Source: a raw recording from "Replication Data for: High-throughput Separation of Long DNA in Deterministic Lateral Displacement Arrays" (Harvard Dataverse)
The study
The authors pump stained, purified DNA through PDMS micropillar arrays (deterministic lateral displacement, designed to sort by size) and test how DNA length, concentration and flow speed affect its sideways position at the outlet. There are no cells; motion is passive.

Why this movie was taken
It is one of a series on a mixture of phage T4 DNA (166 kbp, 8 µg/mL) and phage lambda DNA (48.5 kbp, 24 µg/mL), filmed at several pressures, at inlet and outlet, in two colours. Here: outlet, 3000 mbar (the highest used), mean gap speed about 34 mm/s, about 1x TE with Pluronic. Grey is widefield fluorescence of YOYO-1-stained T4 DNA (FITC filter); lambda DNA was filmed separately. Pillars are unstained: pitch about 18 µm, gaps 2.8 µm, row shift 1/50. Sample enters along one side beside DNA-free buffer; flow is inferred to run bottom to top. 10x, 1.6 µm/pixel; 148 consecutive frames, 101.7 ms apart, 0 to 14.96 s. Exposure is 100 ms, in which DNA travels farther than the field, so moving molecules blur and pattern motion may be aliased. Flow start is unknown.

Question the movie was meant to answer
Where across the array width does T4 DNA leave at this pressure, and is that position steady over time?

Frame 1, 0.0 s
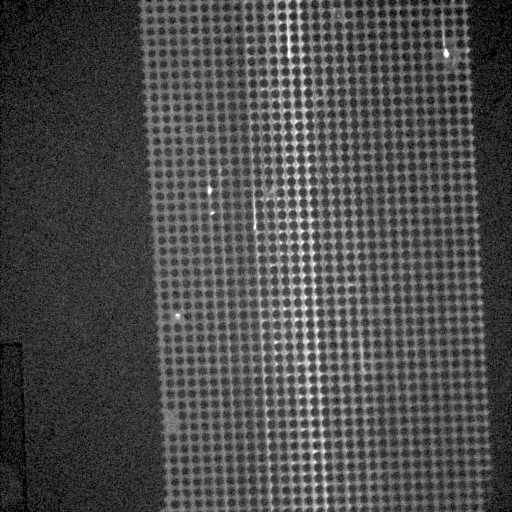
The system is a mixture of purified T4 and lambda DNA being pumped through a pillar array, with only the YOYO-1-stained T4 visible here. Each T4 genome is a flexible chain that coils at rest and stretches under strong flow. In deterministic lateral displacement, small particles follow the streamlines around the pillars, while particles above a critical size are bumped sideways at each row. For this geometry the standard estimate for rigid spheres is about 0.6 µm (formula in PMC7770818), below the size of a relaxed T4 coil, so coils should be displaced. At 34 mm/s, however, shear probably deforms them, making their effective size uncertain. The movie tests where T4 exits and whether that position holds.

T4 is now leaving mainly in a band near mid-width, brightest along a few adjacent lanes and fading unevenly to either side. Passing molecules smear into continuous lanes within one exposure. The weak glow between the remaining pillars could be sparse DNA, dye or background. A few molecules have probably snagged, as threads up to several tens of micrometres long, comparable to T4's contour length. The brightest spot near each side wall sits at the same place in recordings of this array at lower pressures, so it is probably a lasting deposit, not a freshly caught molecule. The one near the right wall now holds a tail pointing toward the top, probably DNA caught on it and drawn out along the inferred flow direction. One frame cannot show whether the band is steady.

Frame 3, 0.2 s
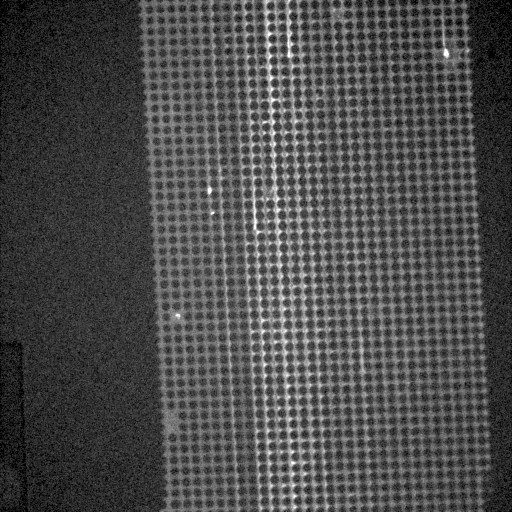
The position where T4 leaves is already fluctuating: within two frames its brightest outflow has moved a few lanes, roughly 40-50 µm, toward the left wall and has spread from a few concentrated lanes into a broader, fainter band. Midway through the interval, T4 was focused into two sharp lanes that stayed between the same pillar columns for most of the view. That is consistent with bumping, though the view spans just under one full period of the row shift.

At this speed the DNA is replaced within one exposure, so this is probably a different batch of molecules exiting elsewhere, not the same ones drifting sideways. An uneven supply, a wandering sample-buffer boundary upstream, or elastic instability of the stretched chains could each cause it; three frames cannot separate them.

The threads hold their places while the lanes around them change, supporting the view that they are snagged DNA. The bright spots hold too, but a fixed position alone does not tell snagged DNA from a deposit.

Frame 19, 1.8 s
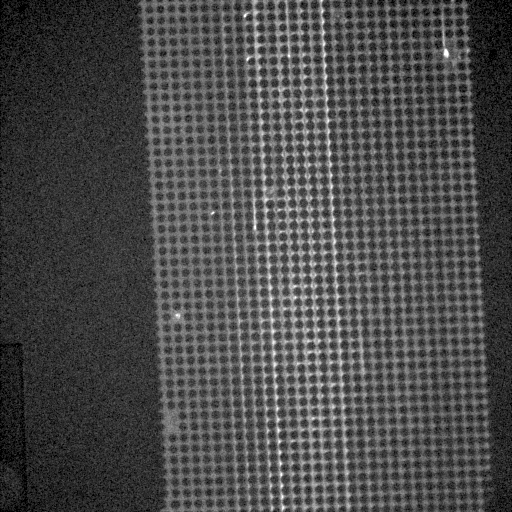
T4 keeps leaving through the same part of the array, but its lanes within that band rearrange too fast to call the exit position steady. The outflow changes from a concentrated core to a broad band of many moderate lanes by 0.7-1.0 s, then to two sharp lanes about four columns apart at 1.3 s and one dominant lane at 1.5 s. It now forms a dim, broad band flanked by two narrow lanes about six columns apart. These changes go in both directions, so the leftward move noted earlier looks like fluctuation, not drift.

Each sharp lane keeps to one gap between columns across the view, consistent with bumping. Denser parcels of DNA probably enter this stretch at different lateral positions, formed by uneven supply or instability upstream; the movie does not yet distinguish these.

Snagging appears reversible: one bright spot left of the band disappeared between 0.8 and 0.9 s, and a thread inside the band near the downstream end lost most of its brightness by 1.0 s while its anchored end stayed. New hooked spots, probably DNA draped on pillars, appeared at the band's left edge near the downstream end.

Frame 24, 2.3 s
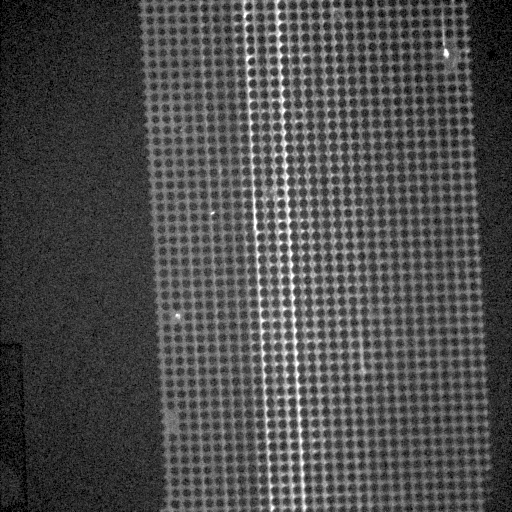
T4 outflow has gone from a broad band to two sharp, intense lanes, so the molecules again change how they share the gaps within a few tenths of a second. The flanking lanes fade by 1.9 s, leaving a diffuse band. At 2.0 s DNA concentrates along its left edge, then evens out, narrows to a left-of-centre core at 2.2 s, and now occupies mainly two lanes about three columns (50-60 µm) apart, with little between or beyond them.

Each lane stays in one gap through the view, as bumped DNA should. Because the columns lean only one column per 50 rows relative to the array axis, bumping can carry DNA sideways by just one column (18 µm) here. Lanes several columns apart must therefore have been set upstream. A single moving genome would spread its light along the whole lane, so lanes this bright probably carry many T4 molecules, or entangled clumps. Neither case settles supply versus instability.

The left lane, also used at 2.0 s, runs along the column of the snagged thread and hooked spots, so DNA caught there has not blocked that path.

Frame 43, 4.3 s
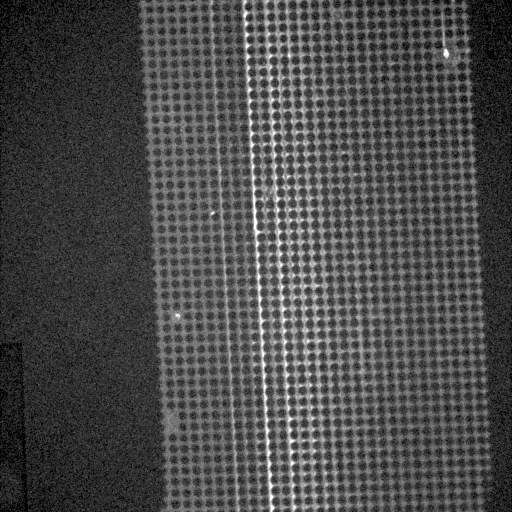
T4 keeps leaving through the same mid-left region while the gaps carrying most of it change, so the position is bounded but not steady. The two lanes give way to a band with a sharp left edge at 2.6 s. The load shifts into gaps just right of that edge at 3.3-3.7 s, then returns, and one dominant lane now runs along the edge with weaker lanes fading to its right.

This asymmetry suggests a recurring left limit, perhaps the sample-buffer boundary or the furthest displacement most T4 reaches. It is not absolute: a faint lane about three columns (54 µm) further left shows at 3.0 s, 3.7 s and now, possibly a small parcel of DNA displaced further upstream.

When the edge lane empties, the snagged thread stays visible in its column, its upstream end fixed. It thus persists as DNA passes, and does not itself create the lane, which comes and goes while the thread remains.

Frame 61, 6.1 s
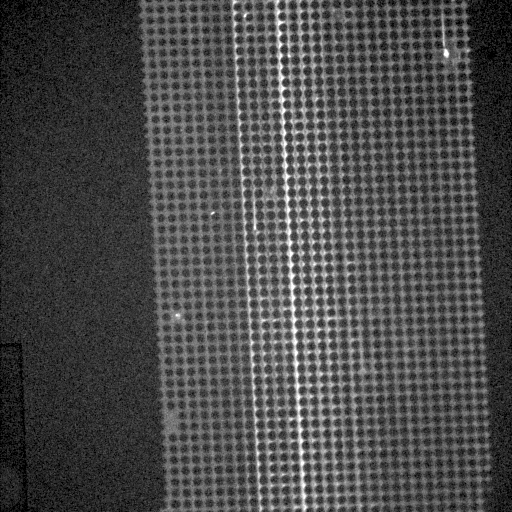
T4 keeps redistributing among the same neighbouring gaps, switching between diffuse and concentrated outflow without settling. The edge lane gives way to a broad band by 4.6 s, and one frame later most of the load runs in one intense lane just right of that edge. The edge lane leads again by 4.9 s. At 5.2 s much of the DNA exits through two intense adjacent lanes, one along the edge and one just right of it. The load is diffuse at 5.5 s, gathers briefly two columns right of the edge at 5.7 s and disperses again. It now runs in one dominant lane three columns right of the edge, with a weaker one about four columns (70-75 µm) to its left.

That weaker lane lies one column left of the snagged thread, so the left limit proposed earlier is only approximate. The faint lane three columns beyond that limit recurs at 4.9 and 5.5 s, which suggests a repeatedly used minor path more than a single stray parcel; it is not evident now.

The thread survives even the intense 5.2 s pulse. At about 5.3 s the tail held near the right wall brightens by roughly half, so it probably caught another strand. Uneven supply could explain such pulses, but flow of strongly stretched DNA could also bunch molecules upstream, and these images cannot separate the two.

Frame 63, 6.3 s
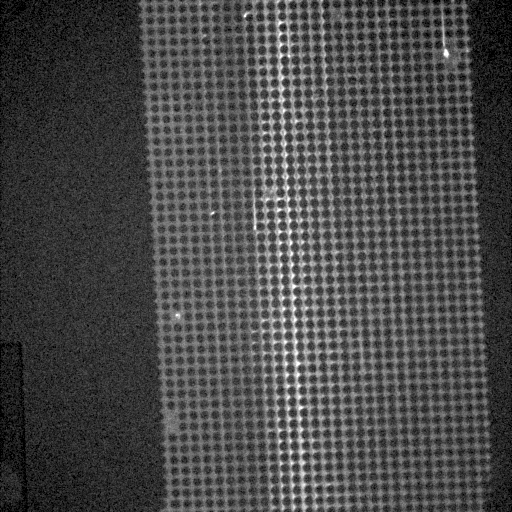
T4 now leaves less tightly focused, but its main route stays centred on the same few gaps, so over these three frames the exit changes mainly in width rather than position. The dominant lane survives to 6.2 s at reduced brightness. By 6.3 s it has broken into a beaded, weaving path shared between two or three adjacent gaps, above a weaker band that still ends just right of the snagged thread. A dense parcel has probably passed, leaving sparser DNA that takes more varied routes around the pillars. Molecules crossing between neighbouring gaps, for instance through unsteady elastic flow, could look the same.

The weaker left lane empties within one frame while the dominant lane persists, so neighbouring paths do not rise and fall together. That argues against a simple change in total supply, though patchy supply remains possible. A faint lane two columns farther left briefly appears at 6.2 s, again near the minor path seen before. The thread and main bright spots stay put.

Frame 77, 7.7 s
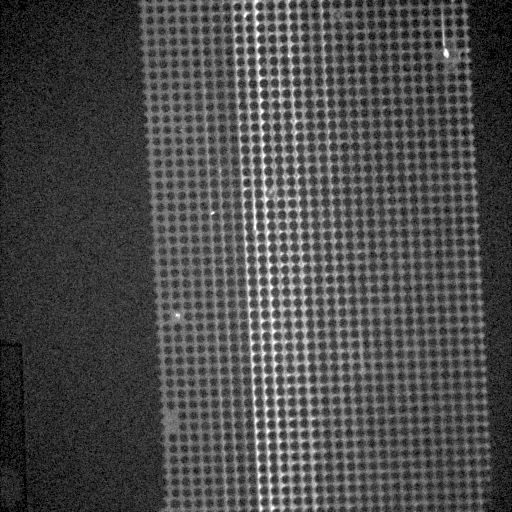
T4 leaves through the same mid-left region, but its heaviest path now jumps back and forth by up to three columns (about 54 µm), not only changing width as in the previous few frames. At 6.5 s, DNA concentrates into one intense lane along the snagged thread's column, with little to its left. By 7.0 s the dominant lane is three columns further right, in about the same gap that led at 6.3 s. At 7.2 s the lead is two columns right of the thread, and a second lane appears one column left of it. By 7.5 s the load is dimmer and runs mainly one and three columns right, and now lanes on either side of the thread's column mark the left side of the outflow, weakening unevenly to the right.

Repeated use of the same gaps suggests that dense streaks of T4 arrive from upstream within a limited lateral range. A wandering sample-buffer boundary or elastic bunching could each do this. The faint path about three columns left of the thread recurs at 7.0 s. The thread outlasts the intense lane in its own column, so it is probably firmly anchored.

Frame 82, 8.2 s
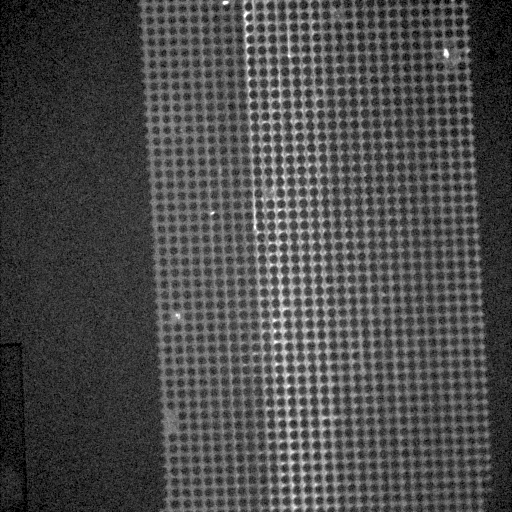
T4 swings from spread-out to tightly focused outflow and back within half a second, again without a lasting shift in exit position. The two lanes flanking the snagged thread's column give way by 7.8-7.9 s to a broad, dim band extending to its right. DNA then gathers into the thread's own column at 8.0 s, becoming one intense lane at 8.1 s. By 8.2 s that lane has emptied in its upstream half but still glows downstream, above a diffuse band. This is probably the trailing end of a dense parcel sweeping out, and fits the inferred flow direction, though newly snagged DNA could contribute.

Snagged DNA also changes. Near the right wall, the long tail disappears between 7.9 and 8.0 s while the bright deposit that held it stays, so the stretched DNA probably either broke under drag, possibly weakened by dye-driven photodamage, or slipped off. A new bright spot, probably freshly caught DNA, appears at the downstream end by 8.1 s, left of the main lane.

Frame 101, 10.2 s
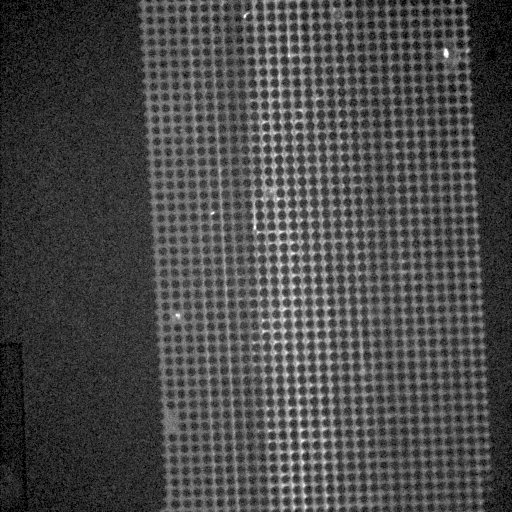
T4 goes through another cycle from focused to spread-out outflow, again within the same narrow range of gaps. By 8.5 s one intense lane runs one column right of the snagged thread. By 8.7-8.8 s it lies two columns right, and at 8.9 s the load spreads over gaps two to four columns right. The load then splits: two main lanes at 9.2 s, in the thread's column and three columns right, and three at 9.6 s, one column left, one right and three right. By 9.9 s the thread's column leads, and now only a broad, dim band remains.

The even two-column spacing at 9.6 s could mean that stretched DNA bunches through its own elasticity. Elastic DNA waves are known from other pillar arrays, but for lambda DNA at 400 µg/mL [PMC10893274], over ten times the total here. A single instance could also be chance or patchy supply.

The minor path three columns left of the thread recurs and is faintly visible now. The spot newly caught at 8.1 s is gone by 8.3 s, so that snag was brief, whereas the thread and the deposit near the right wall, now without its tail, remain in place.

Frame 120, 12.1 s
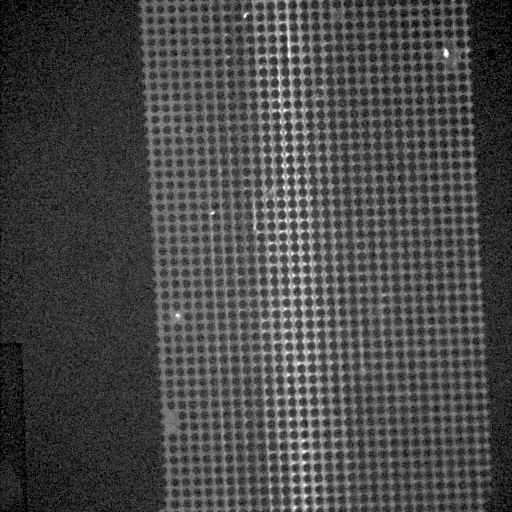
T4 goes through another focusing cycle without settling on one exit gap. The broad outflow gathers into one lane three columns right of the snagged thread at 10.3 s, covers gaps two to four columns right by 10.5 s, and centres about four columns right at 10.8 s. It collapses into one intense lane two columns right at 11.2 s, and the next two frames move that intense load one column right of the thread, where it is strongest at 11.4 s. By 11.5 s three columns right leads. At 11.8 s it runs mainly in the thread's column and three columns right, and now it is a beaded band shared among several gaps.

The 9.2 s pair of gaps recurs at 11.8 s, but the even spacing of 9.6 s does not, so a fixed bunching wavelength looks unlikely. The minor path three columns left of the thread sharpens with the 11.2 s lane yet not with the 11.8 s pair, so it is not simply overflow from dense pulses. Irregular supply or chaotic elastic flow both remain possible.

The thread stays anchored but thins from about 11 s, losing roughly a third of its brightness, so part of the caught DNA has probably broken or slipped away. A spot near the upstream end at 10.5 s is gone one frame later, probably another brief snag.

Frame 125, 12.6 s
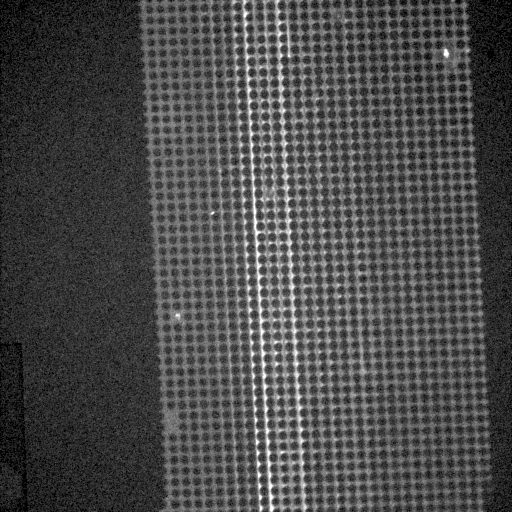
T4 refocuses from the beaded band into two narrow streams, and its heaviest path again switches gaps rather than drifting through those between. By 12.2-12.3 s, dense lanes form a sharp left edge along the snagged thread's column, fading to the right. The load spreads out at 12.4 s, then one intense lane leads three columns right at 12.5 s. One frame later the thread's own column is brightest, with a second lane still three columns right and a weaker one a column left.

The same pair of gaps carried T4 at 2.3, 9.2 and 11.8 s. The two gaps are each used often, however, and over the frames so far their intense lanes coincide about as often as chance would give, so the pair is weak evidence for a preferred spacing. Dense streaks that reach each gap separately would look the same.

The thread remains through 12.5 s and is now masked by its bright lane. A second thread, four columns right near the downstream end, keeps its upstream end fixed throughout and is brighter than it was earlier, so it is probably anchored DNA that has caught more.

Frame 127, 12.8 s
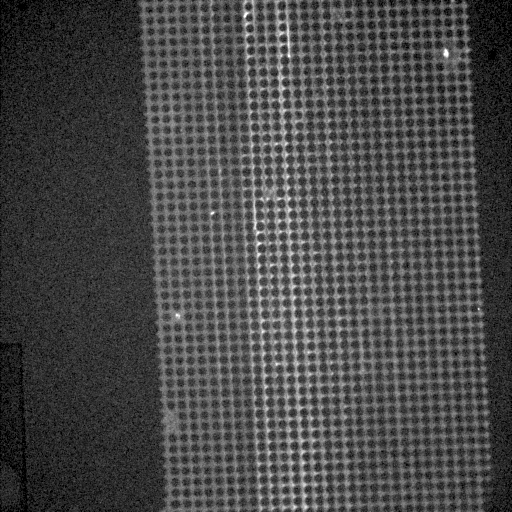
T4 falls back from focused to dispersed outflow in about 0.2 s, and the paired streams end one after the other. The lane three columns right of the snagged thread has largely faded by 12.7 s, while the lane in the thread's own column stays intense. By 12.8 s that lane has also broken up, leaving a dim, beaded band over the same gaps and a few to the right. Dense parcels feeding the two routes have probably passed separately, so the repeated spacing need not mean that the streams rise and fall together. Patchy supply or elastic flow upstream could both do this.

The minor path three columns left of the thread stands out at 12.7 s and weakens by 12.8 s, again keeping its place.

The first thread is visible again with its upstream end in place, so it survived the intense lane, and the second also remains anchored. A small new spot at the right wall may be freshly snagged DNA, but it shows in only one frame.

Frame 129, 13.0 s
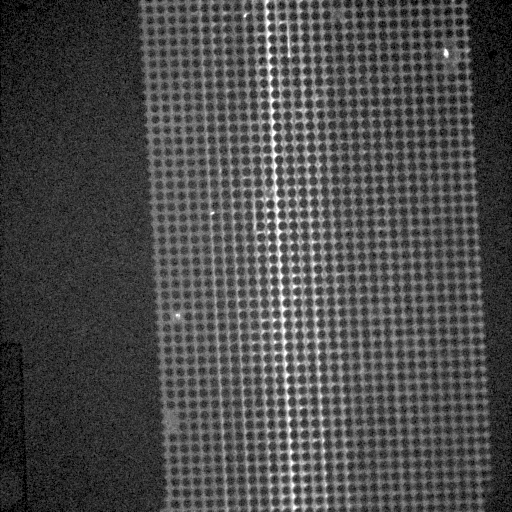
T4 refocuses within about 0.2 s, but through a gap between the two routes that had just emptied. At 12.9 s, the dim band sharpens into lanes in the snagged thread's column and two and four columns to its right, with the middle one strongest. By 13.0 s that middle lane dominates the whole view, the thread's column has dimmed, and a weaker lane runs three columns right of the main one.

The even two-column spacing seen at 9.6 s recurs, but in a different set of gaps and for only one frame. Bunching of stretched DNA could produce such brief order, though separate dense parcels falling into that spacing by chance could too. Faint lanes about two and four columns left of the thread show that the minor outflow also shifts among gaps.

Both threads keep their upstream ends fixed. The spot at the right wall is gone by 12.9 s, consistent with a brief snag or a passing particle.

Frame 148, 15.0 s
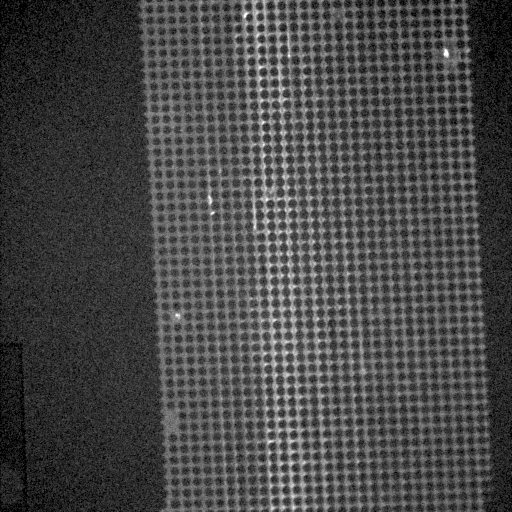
T4 ends the movie still cycling between focused and spread-out outflow, so its exit position is confined but never steady. The load splits between the first snagged thread's column and two columns right at 13.3 s, disperses by 13.6 s and remains broad at 14.0 s. At 14.1 s, and again at 14.3 s, it uses the familiar pair, the thread's column and three columns right. At 14.6 s only the thread's column is intense, and one frame later the lead has jumped four columns right. It now forms a dim band, strongest one and three columns right. The main routes lie about 30-45% of the way across from the left wall, apparently set upstream, but irregular supply and elastic bunching remain unresolved.

From about 13.4 s, DNA has probably snagged about four columns left of the thread, just downstream of an older spot, and it stays through the end. This suggests that some T4 really does travel this far left. The first thread outlasts the movie. The second fades sharply by 13.5 s, leaving mainly its anchored end, so most of the DNA it held has probably gone.

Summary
Purified T4 DNA is pumped through pillars that should bump aside anything larger than the critical size, about 0.6 µm for rigid spheres. Relaxed T4 coils exceed this, but shear at about 34 mm/s probably deforms them. T4 leaves in a band left of mid-width and keeps switching between diffuse and focused outflow. It begins near mid-width (0.0 s), then shifts left by 0.2 s. It concentrates into two lanes at 2.3 s, one sharp lane with weaker ones to its right at 4.3 s, intense lanes at 4.7, 5.2, 6.5, 8.1, 11.2 and 11.4 s, and paired streams three columns apart at 9.2, 11.8, 12.6 and 14.3 s. Between these it spreads into dim or beaded bands, as at 6.3, 10.2, 12.8 and 15.0 s. Each gap's load is largely replaced within 0.1-0.2 s, long compared with transit through the view (about 24 ms), so successive batches of DNA probably arrive differently distributed. Some DNA snags, for anything from one frame to the whole movie: one thread stays anchored throughout but thins by about a third near 11 s, and a second brightens and fades.

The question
The movie answers largely. T4 leaves mostly about 30-45% of the way across from the left wall, on average near 40%, reaching nearly 50% at 0.0 s, with a faint minor path further left. The position is bounded but unsteady: the leading gap often jumps by up to three columns (about 54 µm) from one frame to the next, occasionally more, and no lasting drift is evident after the first frames. Each 100 ms exposure averages many molecules, so faster switching is hidden. This movie alone cannot show displacement or separation. In the companion recording at this pressure, lambda leaves mainly in the right half, toward the right wall, so T4 is probably still displaced leftward from a feed on the right. At 100 mbar T4 peaks about four columns further left than here, so high speed probably weakens its displacement, as shear-deformed coils would. What drives the fluctuations stays open.

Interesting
1. Neighbouring gaps brighten and empty almost independently, while total T4 outflow varies by only about 10%. The gaps in the thread's column and three columns right are often both intense, but no more often than chance predicts. One wandering sample edge should shift all gaps together, so separate dense streaks fit better. Per-gap fluctuation is about as large at 100 mbar, so high-speed elastic instability is not required, though slow flow averages fewer molecules per frame. The independence is clear, the cause uncertain. Vary concentration and viscosity, film inlet and outlet together at shorter exposure, and repeat in a clean device.

2. DNA sits snagged about four columns left of the thread at 0.0 s, is lost by 0.9 s, and snags again within about one row of that place from about 13.4 s, both times just downstream of a persistent spot. Caught DNA or a surface defect may capture more. Confidence is low, with two events. Map snag sites in longer movies, with more Pluronic or a nuclease rinse between runs.

3. The long tail near the right wall brightens by about half near 5.3 s and vanishes between 7.9 and 8.0 s. The bright spot that held it stays, and appears without a tail at the same place in recordings at lower pressures, so a lasting deposit probably catches DNA. The loss is clear; breakage and slippage are not distinguished. Vary light dose and pressure, add oxygen scavenger, and size collected DNA by pulsed-field gel.

